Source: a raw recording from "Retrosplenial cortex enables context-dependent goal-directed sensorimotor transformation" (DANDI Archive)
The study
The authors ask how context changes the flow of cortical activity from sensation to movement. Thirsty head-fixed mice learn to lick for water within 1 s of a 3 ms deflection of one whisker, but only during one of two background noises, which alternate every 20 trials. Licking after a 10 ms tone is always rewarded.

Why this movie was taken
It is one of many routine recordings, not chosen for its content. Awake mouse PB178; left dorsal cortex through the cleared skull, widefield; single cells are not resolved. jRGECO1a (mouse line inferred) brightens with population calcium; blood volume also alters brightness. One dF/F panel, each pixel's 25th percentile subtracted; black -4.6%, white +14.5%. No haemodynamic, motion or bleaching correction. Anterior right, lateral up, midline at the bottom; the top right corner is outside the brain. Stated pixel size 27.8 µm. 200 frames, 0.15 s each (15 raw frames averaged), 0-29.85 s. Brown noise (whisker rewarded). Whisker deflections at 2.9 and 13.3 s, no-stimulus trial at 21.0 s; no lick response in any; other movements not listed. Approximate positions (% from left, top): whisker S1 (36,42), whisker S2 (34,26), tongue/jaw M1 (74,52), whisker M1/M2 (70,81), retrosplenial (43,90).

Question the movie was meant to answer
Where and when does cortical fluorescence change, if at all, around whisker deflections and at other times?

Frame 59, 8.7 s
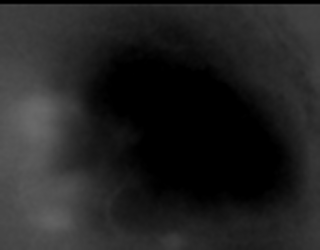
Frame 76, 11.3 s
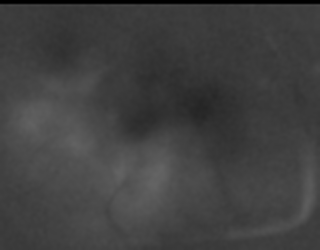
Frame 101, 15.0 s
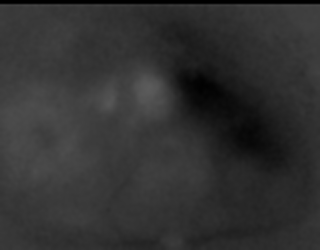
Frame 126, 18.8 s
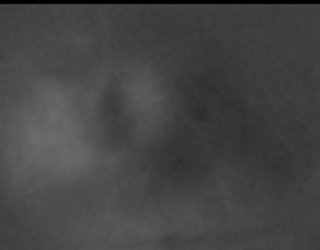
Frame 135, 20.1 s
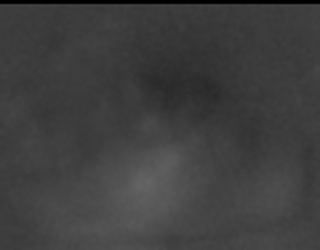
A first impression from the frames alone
Two cortical modes alternate: orofacial trough-burst cycling, and sustained limb-territory bouts. Seen: from about 8 to 20 s the orofacial band swings repeatedly between the scale floor (8.7, 12.4, 13.2, 16.2 s) and brief bursts (10.95, 17.85, 19.5 s), often within one or two frames. The large swings are absent during the medial bouts (0-1, 4.7-7 and 20.3-29 s), and a tongue/jaw S1 site lights again as the last bout ends at 29.6 s. Known: awake quiet rodents show large slow synchronized fluctuations, which arousal suppresses. Inference: the cortex switches state, and in the quiet state orofacial cortex is the most strongly cycling region. Why orofacial cortex should dominate in a thirsty mouse trained to lick is not explained by the background; suppressed lick preparation or covert jaw movement are options.

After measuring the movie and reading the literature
Mouth cortex swings stop during limb-area bouts
In one 30-second clip of a resting mouse, tongue-and-jaw cortex brightens and dims strongly between three bouts of activity in a neighbouring area, probably limb or trunk cortex, and is steady in all three; the cause is untested, and other clips suggest a general quiet or drowsy state rather than something special to the mouth.

What could not be tested comes first: no pupil, video, EEG or spikes were available, so the cause is unknown, and the clip is a 30 s excerpt.

What is seen is solid. In PB178 the tongue/jaw S1-M1 band falls to the display floor near 8.7-9.0, 12.45, 13.2 and 16.35 s and peaks at 10.95, 17.85 and 19.5 s, with steps of up to 6.7% in 0.15 s. In 3 of 3 bouts of a medial, probably hindlimb/trunk, territory the band is raised but steady, calmer than every equally long window outside the bouts. The change is regional: step variability is 3.8-fold higher between bouts in tongue/jaw S1, and not higher in auditory, retrosplenial, posterior or medial cortex. The swings are irregular, and the relighting at 29.6 s is a small spot.

Artefacts are unlikely for the fast swings: two tdTomato mice show about 0.3% step variation at this site against 1.86%. They are different animals, and the bout plateau itself contains vessel-like signal. Percentile subtraction adds only a constant. Frame averaging can alias a 3-6 Hz rhythm into these frames, so exact timing and irregularity should not be trusted, though it cannot create amplitude.

Repetition is mixed. PB177 repeats it in 3 of 3 bouts. PB185 shows it in 1 of 2, the exception being lick-linked, but has no comparable large swings. The second PB178 clip shows it in 0 of 4 weak bouts. The total is 7 of 12; restricting to strong bouts gives 6 of 7, but that restriction was post hoc. Nor is the mouth special: posterior, probably visual, cortex is the most variable site in 2 of 4 calcium clips and can swing opposite to orofacial cortex. The parts are not independent either; one pattern holds 65% of quiet step variance.

My reading, inferred at about 65%, is a quiet, disengaged or drowsy synchronized state between movement or arousal bouts. Covert jaw movement is the main rival (about 20%). The nearest paper opened, PMC7758730, reports greater 3-6 Hz fluctuation before missed trials, global but strongest in somatomotor cortex. Head-fixed mice often fall asleep (PMC7758068). The source paper's passages read do not describe these swings.

What may be new is only the confinement to the orofacial band and its stop during strong medial bouts. It rests on few bouts, and a probably close paper could not be opened. The authors' jaw, whisker and pupil tracking over the whole session would decide it.

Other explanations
1. Covert jaw, tongue or licking-related movement, about 20%. For: tongue/jaw S1 and M1 step together (0.96); absence of a scored lick does not exclude mouth movement. Against: many events are falls; similar swings occur in posterior cortex. Not tested: no video.
2. Haemodynamics, motion or stray light, about 4% for the fast swings. Against: tongue/jaw step SD 0.30 and 0.33% in 2 of 2 tdTomato mice vs 1.86%. For: a fine-structure (high-pass) component correlates -0.94 with the band (band edges may explain this, untested) and band steps correlate 0.43 with the out-of-brain corner, though there the SD is only 0.04%. The tdTomato mice are different animals and a different line. The bout plateau itself carries vessel-like signal (component correlating 0.92 with the medial trace), so its size is unsafe.
3. Display ceiling calming the band: about 1%; band is 3-5%, ceiling 14.5%.
4. Whisker response: about 2%. Troughs begin before or at deflections, and nearly all swings are away from stimuli.
5. Chance alternation in 30 s, about 8%; reduced by 3 of 3 in PB177.

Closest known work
Nearest opened: PMC7758730 (Jacobs 2020, passages): widefield calcium in task mice; 3-6 Hz power is higher before misses than choices, global, with largest effects in somatomotor cortex. Same: state-dependent fluctuation, strong in somatomotor cortex. Differs: 3-6 Hz, global, barrel-cortex ROI, no orofacial band or limb bouts. Left as possibly new: confinement to the orofacial band and its stop during medial bouts.
PMC5883328 (Shimaoka 2018, opened): arousal effects differ by area in voltage imaging; no orofacial swings.
PMC6342525 (Fernandez 2018, opened): sensory-cortex-specific NREM rhythms; scored sleep and LFP.
PMC7758068 (Turner 2020, opened): head-fixed mice often fall asleep; supports drowsiness only as an option.
PMC10015011 (abstract only): more local, fewer hemisphere-scale waves as mice awaken.
Shahsavarani 2023, cited by the source, could not be opened; from its title (behavioural states and cortex-wide dynamics) it may be closer, so novelty is unsafe.

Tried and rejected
Periodicity: not found. Stimulus drive: rejected. Orofacial dominance as a rule: rejected, 2 of 4 clips. Band level as sole cause: partial correlation stays -0.37 (main) and -0.36 (PB177) but is -0.09 and -0.12 in PB178 pink and PB185. Specificity: the same statistic is +0.10 posterior and +0.19 RSC in the main clip; in tdTomato tongue/jaw S1 it is -0.07 and -0.08, though tongue/jaw M1 in PB195 is -0.15, p 0.01.
Processing: the 25th-percentile subtraction is a constant per pixel and cannot make or stop swings; smoothing is 0.8 px. No repeated frames (minimum difference 2.7 grey levels). Averaging 15 frames at 100 Hz keeps 0.51 of a 4 Hz and 0.30 of a 5 Hz rhythm and aliases them to 2.67 and 1.67 Hz, so apparent single-frame timing and irregularity may be partly aliased 3-6 Hz activity. Only 20% of quiet band power lies above 1.5 Hz, and averaging cannot create the amplitude. The clip is a 30 s excerpt from a session of about 74 min; alternation over the session is untested. My first report called the bout effect absent in PB185; that was the rank correlation, and the bout test shows 1 of 2.

